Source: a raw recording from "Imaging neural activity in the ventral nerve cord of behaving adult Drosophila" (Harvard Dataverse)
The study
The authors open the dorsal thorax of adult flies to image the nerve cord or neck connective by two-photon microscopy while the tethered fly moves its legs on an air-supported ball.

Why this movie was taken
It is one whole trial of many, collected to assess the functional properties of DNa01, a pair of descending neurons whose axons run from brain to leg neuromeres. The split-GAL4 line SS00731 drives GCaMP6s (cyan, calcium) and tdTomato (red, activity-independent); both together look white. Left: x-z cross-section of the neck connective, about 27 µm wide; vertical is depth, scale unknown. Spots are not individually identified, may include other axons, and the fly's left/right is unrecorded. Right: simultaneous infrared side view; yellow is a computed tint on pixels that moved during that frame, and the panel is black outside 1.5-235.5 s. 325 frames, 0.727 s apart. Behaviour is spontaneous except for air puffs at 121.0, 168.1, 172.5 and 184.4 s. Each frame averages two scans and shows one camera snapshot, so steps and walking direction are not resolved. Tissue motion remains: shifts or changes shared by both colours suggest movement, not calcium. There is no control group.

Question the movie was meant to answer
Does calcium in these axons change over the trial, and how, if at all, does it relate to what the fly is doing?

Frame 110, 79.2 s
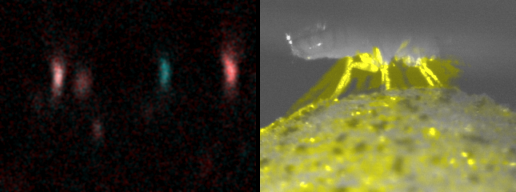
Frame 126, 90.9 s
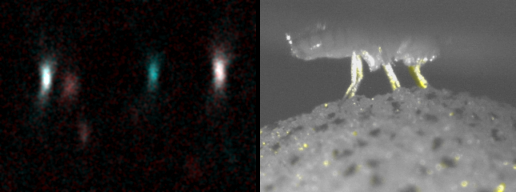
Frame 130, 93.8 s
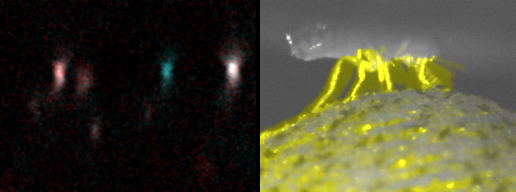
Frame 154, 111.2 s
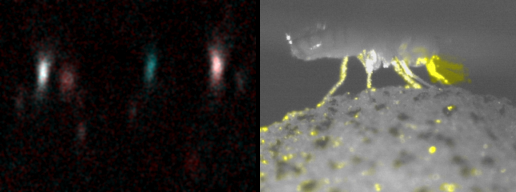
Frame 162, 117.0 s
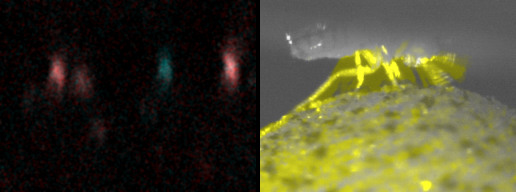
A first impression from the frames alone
The axon nearer the middle profile is recruited first at most later restarts. Seen in the notes and frames: the nearer axon gains GCaMP6s relative to tdTomato first near 81.4, 93.8, 105.4, 119.2, 147.6, 170.8, 173.8, 184.7 and 215-216 s. The farther clearly leads only at 157.7 s, and earlier restarts (21.8, 64-67 s) look about equal. Known: in other work a left-right DNa01 difference accompanies turning. Inference: the fly may tend to start walking with a turn to one side, or one DNa01 may be more excitable or nearer threshold after a pause. A different reporter ratio can shift apparent level but does not easily make one axon wait seconds. The bias seems to appear only after the first minute or so, which would fit a changing state better than fixed anatomy.

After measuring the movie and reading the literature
One steering axon often leads, in one trial
In this four-minute recording one of two steering-related nerve fibres rose more at 10 of 13 restarts of walking, but no significant preference appeared in two other recordings of the same fly, so it may just reflect which way the fly turned, or chance.

DNa01 is a left-right pair of descending neurons associated with steering in walking flies. The first reader saw the axon nearer the middle profile brighten first at most restarts after about the first minute and proposed a starting bias or changing excitability.

Two things limit that claim from the start. Turn direction cannot be recovered from these movies, so the test of cause was not possible; a motion-blur attempt was uninformative. And strict onset order is not significant: nearer first 9, farther first 3, one tie of 13 restarts, p=0.15.

What is seen is an unequal early rise. The nearer axon's calcium/red ratio, scaled to its own range, rose more in 10 of 13 restarts (Wilcoxon p=0.013, sign test p=0.09), and in 12 of 13 after one rough decay correction or 10 of 13 after another. Across four movies, one p value this small arises by chance about 5% of the time. It is mainly calcium: the red channel alone gave 5 of 13, and narrower windows and GCaMP alone agreed. Averaging two scans, smoothing, clipping and tissue shifts could blur timing by about a frame, but not make the several-second leads at 116 or 169 s; ratios without clipped pixels correlated at 0.998 or better. Red did shift between sides at restarts in trial 1356, so motion is not nil.

The claim of emergence after the first minute is not supported (3 of 3 early, 7 of 10 later), though the early events are few and ambiguous.

The preference is not shown to belong to the fly. The nearer axon rose more at 7 of 15 restarts in trial 1356 and 10 of 13 in 1404, neither significant; the other fly gave 4 of 7. The fly3 pool is 27 of 41, p=0.12. The three trials are not shown to differ either (p=0.09), and leading sides do not come in runs. So a small bias is possible but unsupported.

The source paper already reports that the two DNa01 cells are only moderately correlated and that one-sided activity accompanies turning to that side; my correlations, 0.62-0.70 in this fly, are close. Later recordings link the right-left DNa01 difference to rotation. Leads in either direction are what that rule would give if restarts include turns, which is inference here; chance is the other ordinary account. I found no published count of side order at restarts in the passages read, but little is left as new. The archived ball rotations for all of this fly's trials would decide whether each lead matches a turn and whether any preference remains.

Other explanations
1. Chance, about 28% (see best explanation). For: onset order p=0.15, sign test p=0.09, four movies examined. Against: Wilcoxon, shift null and decay-corrected count.
2. Persistent excitability or side preference of one DNa01, about 6%. For: main-trial rise; 1404 10/13; fly3 pool 27/41; R dominant in slightly more walking frames than L in main (31% vs 20%) and 1356 (30% vs 23%), though equal in 1404 (27% each). Against: 1356 7/15; pool p=0.12; no same-side runs.
3. Residual calcium in L from the last bout. Contributes at 48 and 64 s. Against as sole cause: decay correction keeps the lead, fitted lead at equal starting level remains positive (0.16), and R leads at 116, 169 and 214 s when both start near zero. For: with both low only 6/8, p=0.11.
4. Motion, averaging, clipping or neighbour spill, under 2% as whole cause. Against: tdTomato alone 5/13, tight window and GCaMP alone agree. For some contribution: tdTomato itself shifts between sides at restarts in 1356 (12/15, p=0.02) and marginally in 1404 (3/13, p=0.06).
5. Fixed reporter or kinetic difference, under 1% as whole cause. In main L does decay slightly more slowly after stops (0.32 vs 0.18 at 1.5 s later), but only 2 stops; the other two fly3 trials show equal decay.

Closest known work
Nearest: PMC6197219 (opened): same neurons, line and dataset; one-sided DNa01 events accompany turns to that side. What is left as new: only a count of side order at restarts in one trial, which did not repeat significantly. PMC12279373 (opened passages): DNa01 predicts low-gain steering; dual DNa01 recordings relate rotation to the right-left firing difference; both hyperpolarise when the fly stops. Differs: electrophysiology; no side-order bias at starts in passages read. PMC12778575 (opened passages): DNa01 calcium in 10 flies; right-left difference correlates with rotation. Differs: no restart order found. PMC9605690 (opened passages): turn-encoding descending populations on both sides. PMC10248140 (abstract only): individual locomotor handedness in flies; behaviour, not DNa01.

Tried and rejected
Turning from motion-blur orientation and sharpness in four ball regions: weak (|rho| 0.2 or less), sign changed between trials of the same fly; some shift-null p values were below 0.05 among 48 comparisons; no known-turn case validates the measure and the still-frame comparison failed, so it proves nothing either way. Also tried: rank normalisation, longer pauses, looser quiet threshold (main 10/14, p=0.025), tight windows, single channels, four decay constants, strict onset order, puff exclusion, run structure and a trial-heterogeneity test. In 1404 the rise count falls from 10/13 to 8/13 after decay correction and to 6/13 with the rectified version, but both-low restarts give 7/9 (p=0.20).

